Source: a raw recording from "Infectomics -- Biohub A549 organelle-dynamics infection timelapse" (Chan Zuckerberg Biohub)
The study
Live A549 human lung adenocarcinoma cells carrying fluorescent reporters are filmed over time on Mantis, a combined label-free and light-sheet microscope, without virus or after Zika or dengue infection. With this marker, the listed conditions are uninfected control (9 fields, well B1) and dengue virus at MOI 5 (9 fields, well B2).

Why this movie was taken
It is one uninfected control field from well B1, with no virus or vehicle added, for comparison with infected wells; it was not chosen for any event. Top panel: fluorescence, green = H2B (nucleus), magenta = CAAX (plasma membrane). Bottom panel: label-free phase of the same field, one plane. No channel reports infection. There are 44 frames, 28.1 min apart, from 4 h to 24.13 h after the other wells were infected (taking the archive's hours post perturbation as the first frame); 0.182 µm per pixel. Fluorescence is a projection that may not span the cells' whole depth, shown at fixed contrast with gamma 0.7; the brightest parts can saturate. Bleaching, drift and focus are not corrected. Fields of one well may overlap, so they are not independent replicates.

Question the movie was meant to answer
How do the nuclei, plasma membranes and overall appearance of uninfected A549 cells behave over about 20 h?

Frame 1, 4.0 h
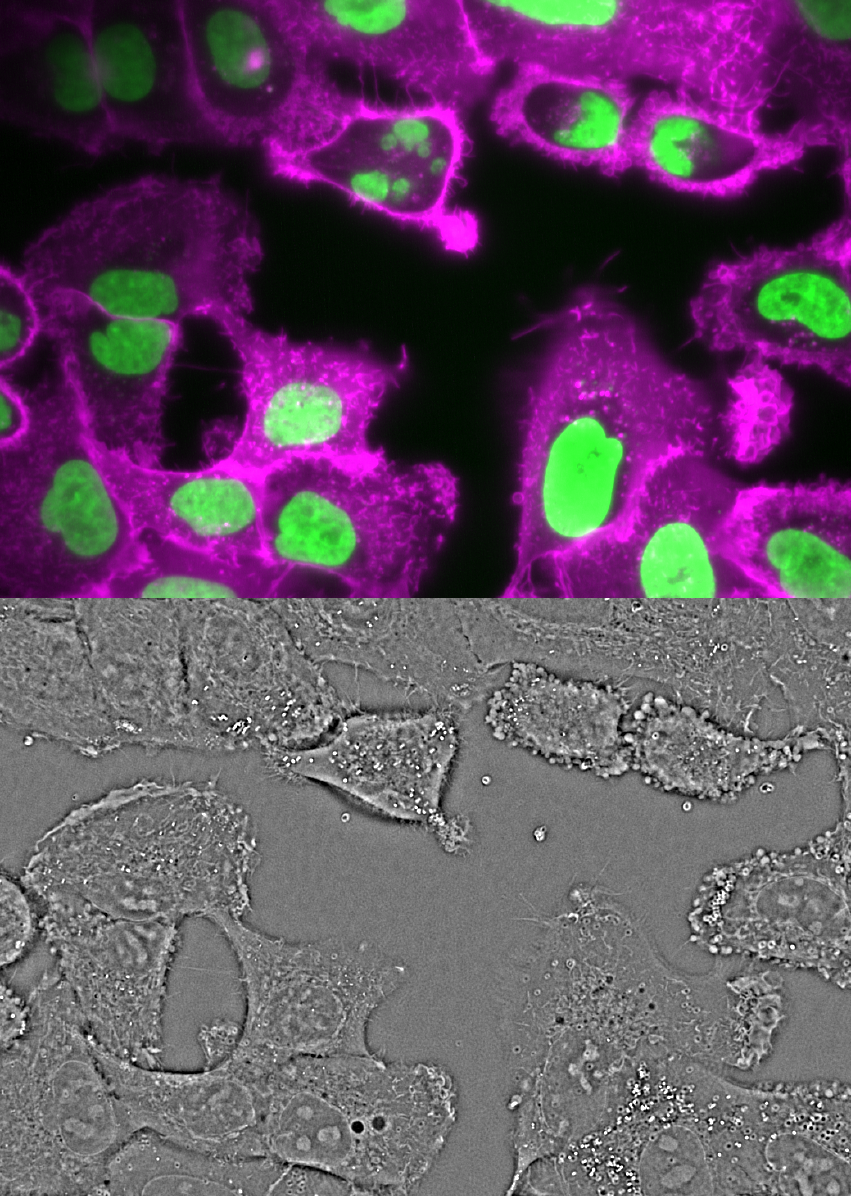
These A549 cells, an epithelial line derived from a lung adenocarcinoma, adhere, migrate and divide as a loose sheet. H2B is built into nucleosomes, so it reports chromatin; the lipid-anchored CAAX reporter marks the plasma membrane, and its internal puncta are probably endocytic or other trafficking membranes. Phase adds nucleoli, granules and vesicles. With no virus added, the field asks how much division, movement and death these cells show on their own over about 20 h, the baseline for judging dengue effects.

At the start, the culture is subconfluent and mostly healthy: flat cells have smooth-edged interphase nuclei with clear nucleoli, and they extend ruffles and thin protrusions into open substrate. H2B brightness differs widely between cells, probably through reporter expression, although DNA content may contribute. Two nuclei facing each other across a thin membrane at left look like sister cells, as may the compact upper pair, whose nuclei sit toward their shared border and whose edges are covered in bleb-like bulges. No condensed mitotic chromosomes are evident.

One angular cell holds several separate chromatin bodies of unequal size within a continuous membrane. Faulty chromosome segregation could produce this, as could apoptotic fragmentation; its later behaviour should help separate them. Uninfected cells are therefore not uniformly normal.

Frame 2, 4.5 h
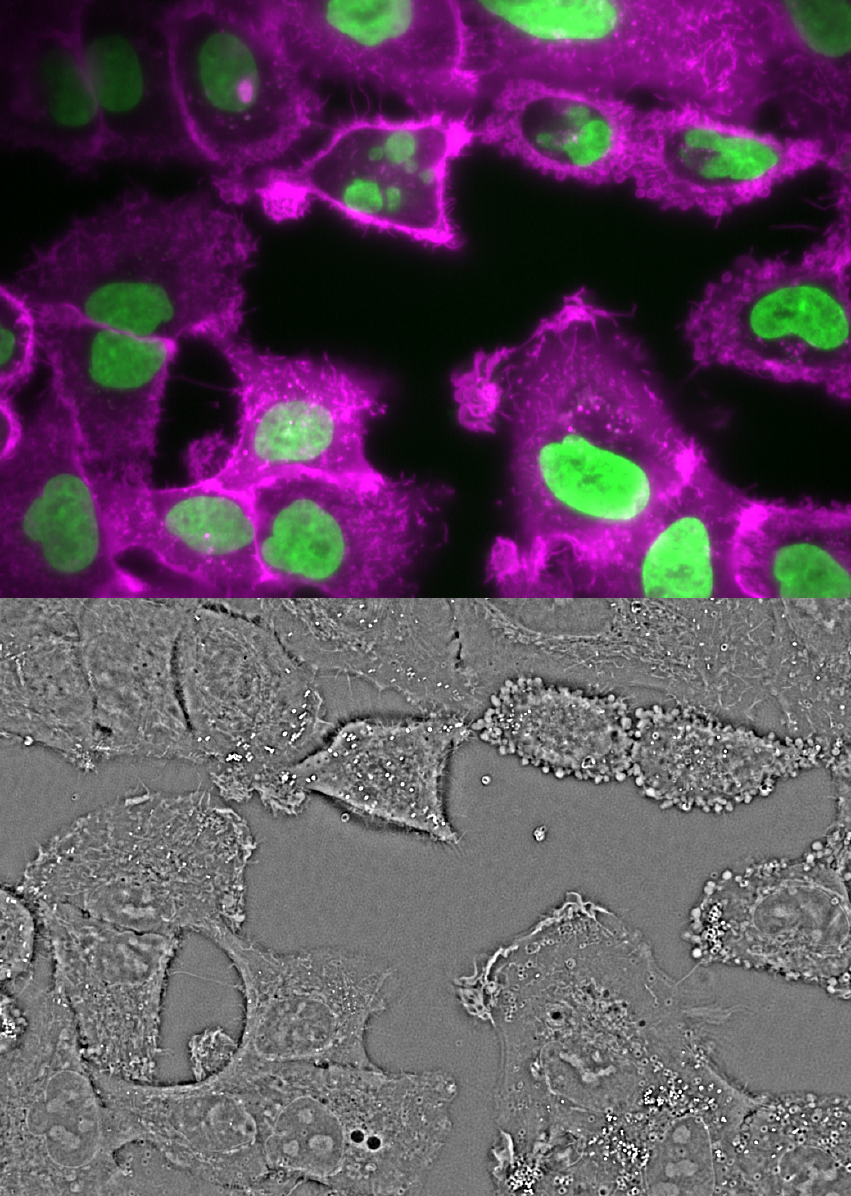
The cells are repolarising: within 28 min, actin-driven protrusion has moved to new edges. The large cell beside the central gap has lost its broad ruffle on the side facing its right-hand neighbour, leaving a small membrane-rich patch and fine strands that are probably retraction fibres. It now ruffles along its upper edge and on the opposite side, spreading into open substrate. Its nucleus has turned with this reshaping, probably pulled by the cytoskeleton. A local shift in Rac-driven actin assembly against Rho-driven contraction is a likely cause, though neither is reported here.

The angular cell has also lost its lower ruffle, and a new one appears at its opposite tip. Its chromatin bodies remain separate inside an intact, active membrane, which favours a long-lived micronucleated or multilobed state over apoptosis, without excluding early death.

The upper pair still bleb heavily, while their chromatin has changed from one-sided masses to more lobed, extended shapes. Nuclear remodelling after division could explain this, but no division was seen.

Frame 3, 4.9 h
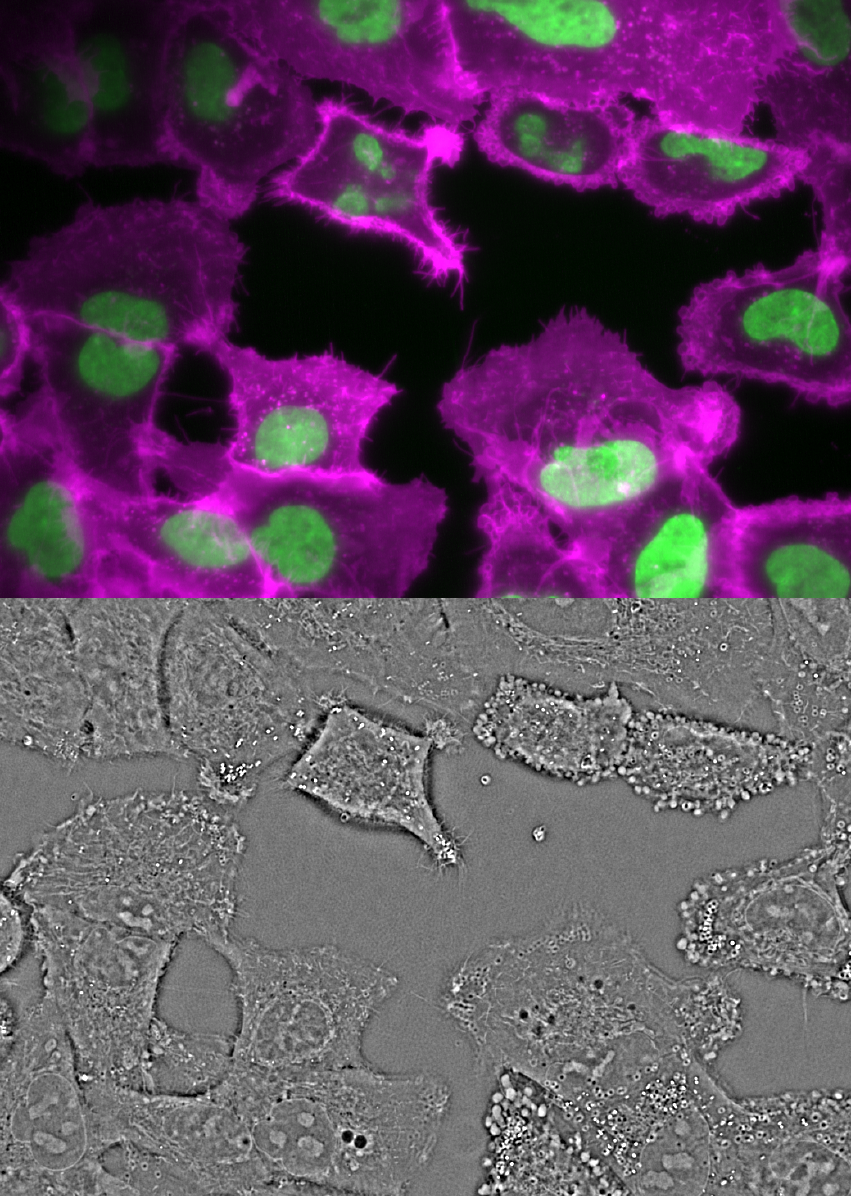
The large cell beside the central gap has turned its curled ruffles into a broad, flat lamella. At 4.5 h its membrane was heaped into folds at two points of the front. Those folds are now largely gone, and a thin fan with short spikes lies against the substrate, as expected if branched actin pushes the edge forward while new adhesions hold it down. Membrane heaps up again only on the side facing its right-hand neighbour. Its nucleus has turned again; the notch facing the lamella, beside a small lobe, was already there at 4.0 h, so it is an existing feature of this nucleus rather than a fresh dent. Its paler look may partly reflect overlying membrane signal. A heavily blebbing neighbour now borders its rear.

The angular cell has pulled away from its left-hand neighbour and lengthened its lower corner into a filopodia-rich arm. Its chromatin bodies have shifted but remain separate, so continued motility further weakens the case for apoptosis.

A thin sheet now covers the lower part of the small gap at left. The upper pair still bleb, with irregular nuclei; no cell is visibly in mitosis.

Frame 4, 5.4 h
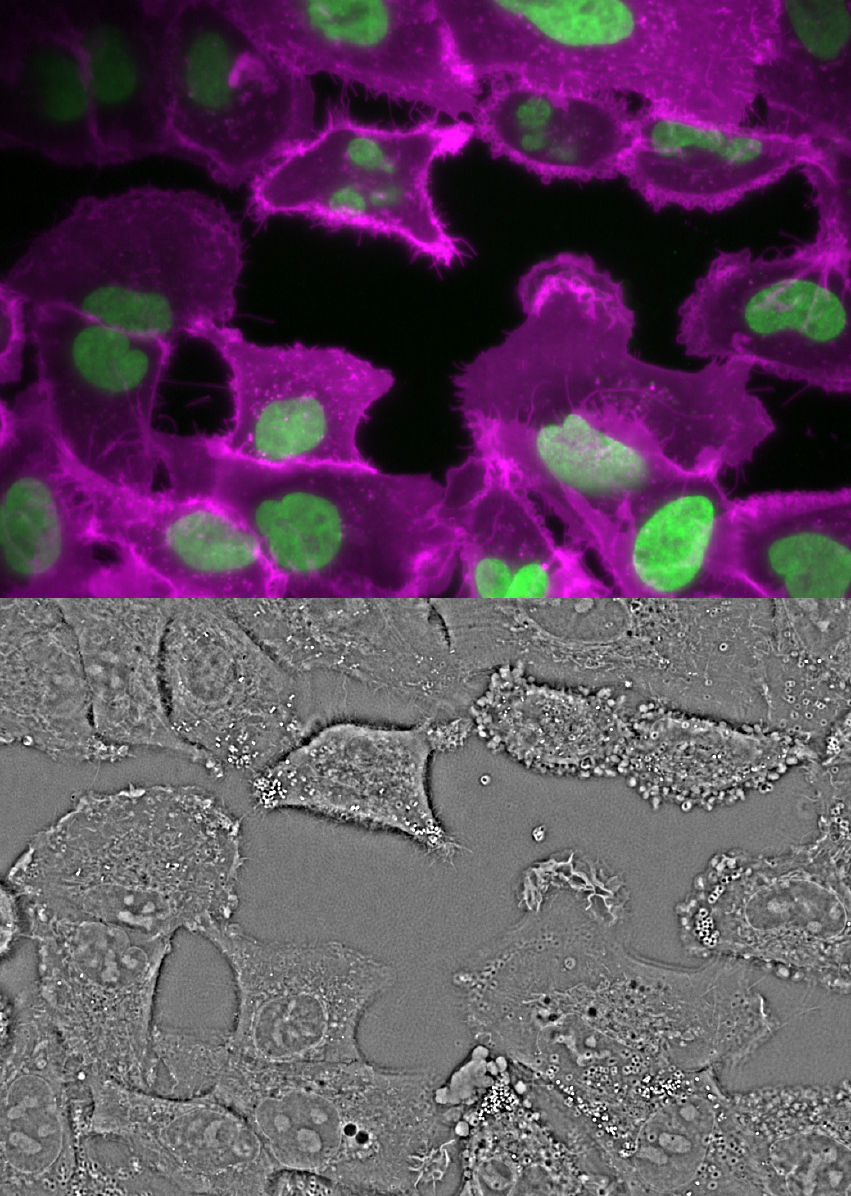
The large cell beside the central gap has split its broad front into two competing protrusions. One lobe pushes farther into open substrate, its margin folded back into curled ruffles, as happens when actin assembly outpaces adhesion. The other is a flat sheet that replaces the heaped membrane on the right-hand side. The smooth, inward-curving edge between them is probably held by contractile actin bundles spanning adhesion sites. So flattening at 4.9 h was one phase of a protrude, fold and respread cycle. Its nucleus has tilted but keeps the same small lobe, suggesting a lasting shape defect as well as passing force.

The lower-left cell's lamella has reached the blebbing neighbour at the rear, closing the channel between them. That neighbour, now farther into view, contains two abutting chromatin lobes: a binucleate or deeply lobed state, cause unknown.

The angular cell has shortened its lower arm and extended its left corner back toward its neighbour. Its chromatin bodies persist, and the upper pair still bleb.

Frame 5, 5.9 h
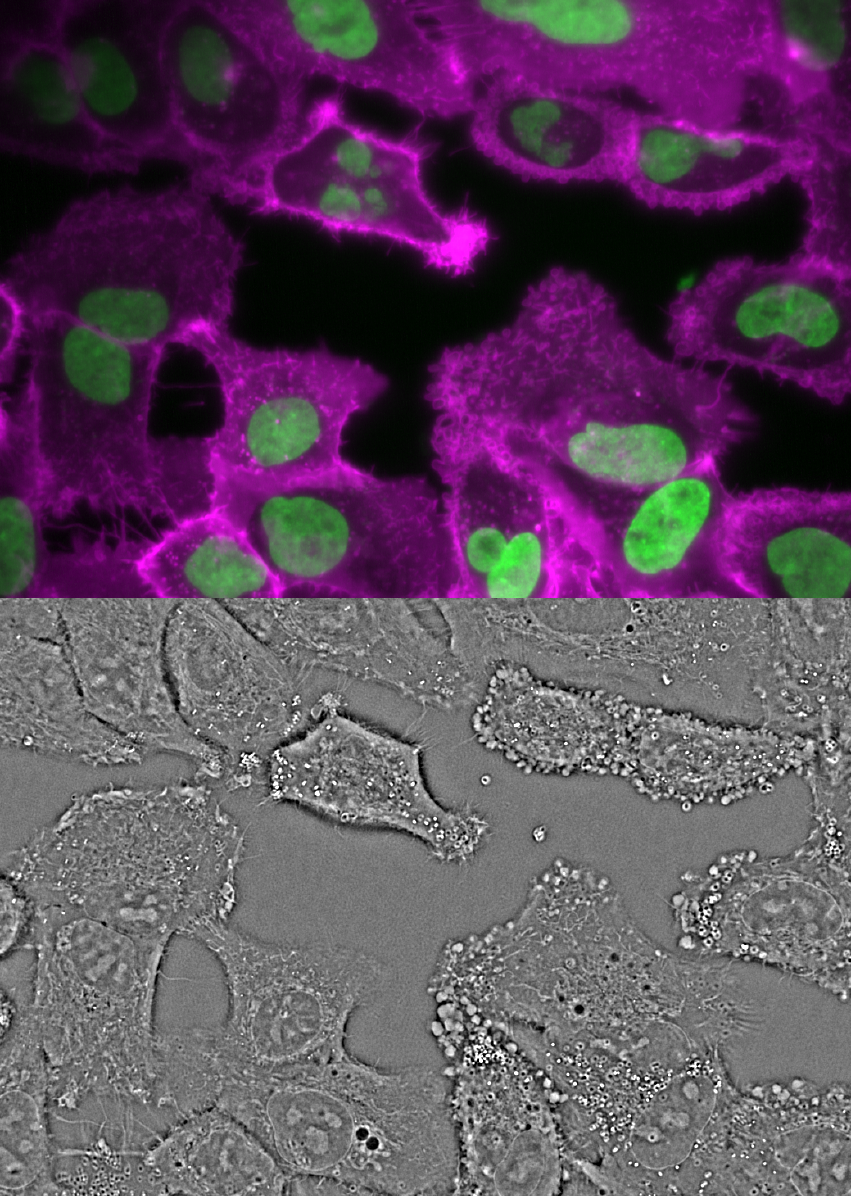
The large cell beside the central gap has switched from sheet-like protrusion to blebbing. Half an hour ago its front was a smooth lamella with one ruffled lobe; now small, rounded, membrane-bound blebs bead its leading and upper-left margins, short folds cover the upper surface, and the sheet facing its right-hand neighbour has drawn back over fine strands. Phase shows the same beaded edge, so the surface itself has changed. The largest blebs, farther down its left side, ring the granule-packed tip of the bilobed neighbour, which has pushed up alongside, so two cells bleb at once. Blebs form where pressure from actomyosin contraction pushes membrane off a weakened cortex, so contractility has probably risen or membrane–cortex attachment loosened. Imaging stress or early injury could do the same, but the large cell remains spread, with an intact, uncondensed nucleus. The protrude, fold and respread cycle proposed at 5.4 h is therefore incomplete.

The angular cell has withdrawn its upper-right corner from the blebbing pair and now concentrates folded membrane at its lower arm. Its separate chromatin bodies persist. The pair still bleb, and the right-hand nucleus now shows a rounded body with a narrow extension, suggesting deformation or abnormal lobing rather than apoptotic collapse.

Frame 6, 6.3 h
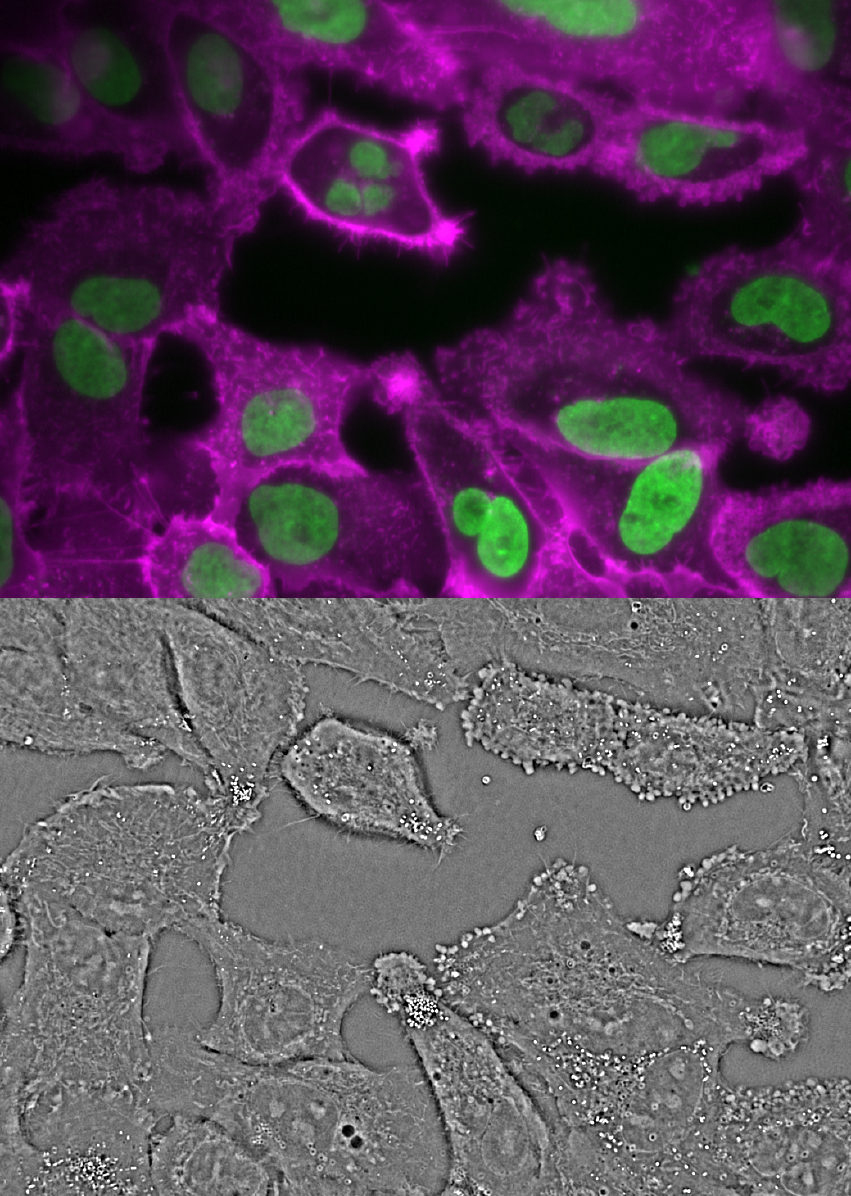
The large cell beside the central gap is calming: the dense blebs and surface folds of 5.9 h have thinned, leaving a flatter sheet with blebs mainly at its leading lobe and upper margin. Blebs retract when the cortex regrows and contracts beneath them, so recovery within about half an hour argues against progressive injury. Its nucleus now looks like a smooth oval without the small lobe; the lobe may have flattened or turned out of profile, and one frame cannot show whether it has gone. The overlying membrane speckle has faded too, supporting membrane overlap as a cause of its earlier paleness.

The bilobed neighbour has lost most of its large blebs and polarised into a slender arm ending in folded membrane, with granules packed behind it, and its tip nears the cell to the left. Its blebbing, like the large cell's, is therefore reversible.

The angular cell has detached from its left-hand neighbour, shortened its lower arm and raised a new upper-right protrusion; its chromatin bodies persist. The upper pair still bleb.

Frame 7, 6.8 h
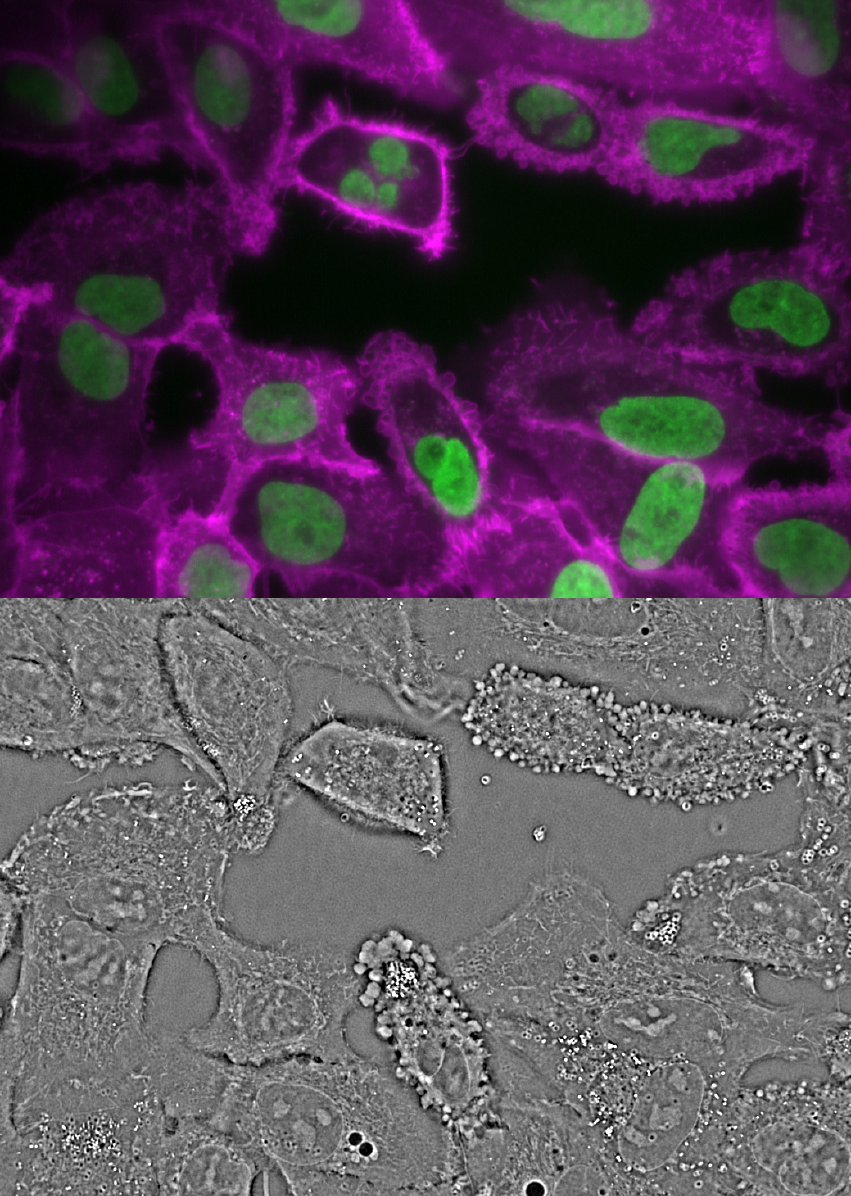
The bilobed cell has contracted into a compact, blebbing body. Its long rear has withdrawn, leaving a fringe of membrane strands that are probably retraction fibres, while its slender arm has shortened and broadened into a bleb-crowded front still packed with granules. Blebs now ring the whole cell. Raised actomyosin tension that released rear adhesions and increased internal pressure would explain both changes. Its two chromatin lobes overlap more, as expected if the shrinking cell squeezes them together, but they are not condensed into chromosomes and phase still shows a nuclear outline. That argues against mitotic rounding and gives no sign of apoptotic chromatin collapse, although early death remains possible.

The large cell beside the central gap has done the reverse: its edge blebs are gone, replaced by a thin lamella with fine surface folds. This completes the recovery begun at 6.3 h. Its nucleus has shifted rightward as the cell extends that way and shows its small lobe again, so the lobe is a lasting feature that can be hidden from view.

The angular cell has drawn taut edges between its corners and again nearly touches its left-hand neighbour; its chromatin bodies persist. The upper pair still bleb.

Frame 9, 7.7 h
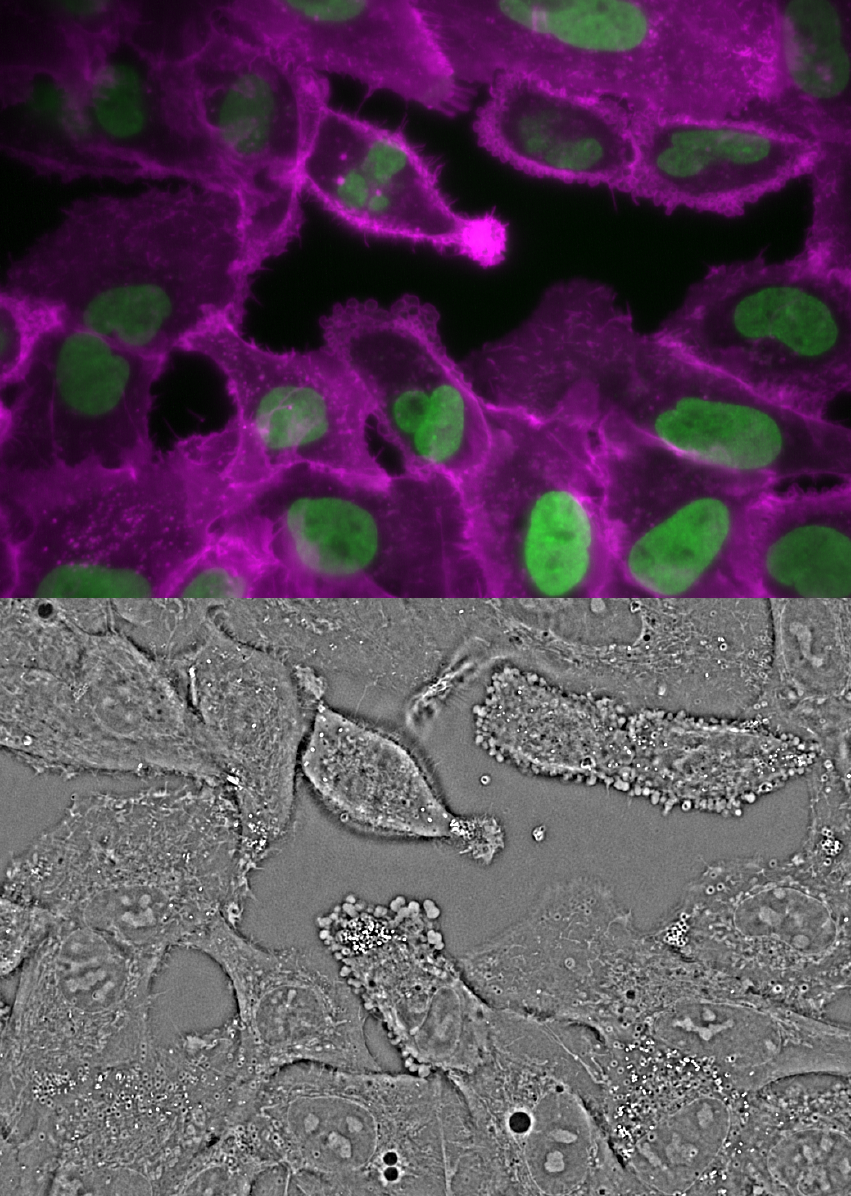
The angular cell has broken its four-cornered symmetry and become a spindle. It stays tethered to its left-hand neighbour at one end, while the opposite corner, only a small spiky tip at 7.3 h, now carries a swollen, filopodia-rich knob of membrane on a narrow neck. The strong CAAX signal there probably reflects densely folded membrane, as expected if actin assembles at one pole while contractile sides hold the rest in. Its chromatin bodies persist without visible condensation, so a motile cell with an abnormal nucleus still fits better than apoptosis.

The bilobed cell is recovering polarity. Blebs that ringed it at 6.8 h now crowd its broadened, granule-filled front, while its right flank has smoothed and spread. Locally weak cortex at the front could let pressure drive this advance. Its nuclear lobes lie more side by side, consistent with relaxed compression, and early death looks less likely.

A bright-nucleus cell has moved up behind it from below. The upper pair still bleb; no mitosis is evident.

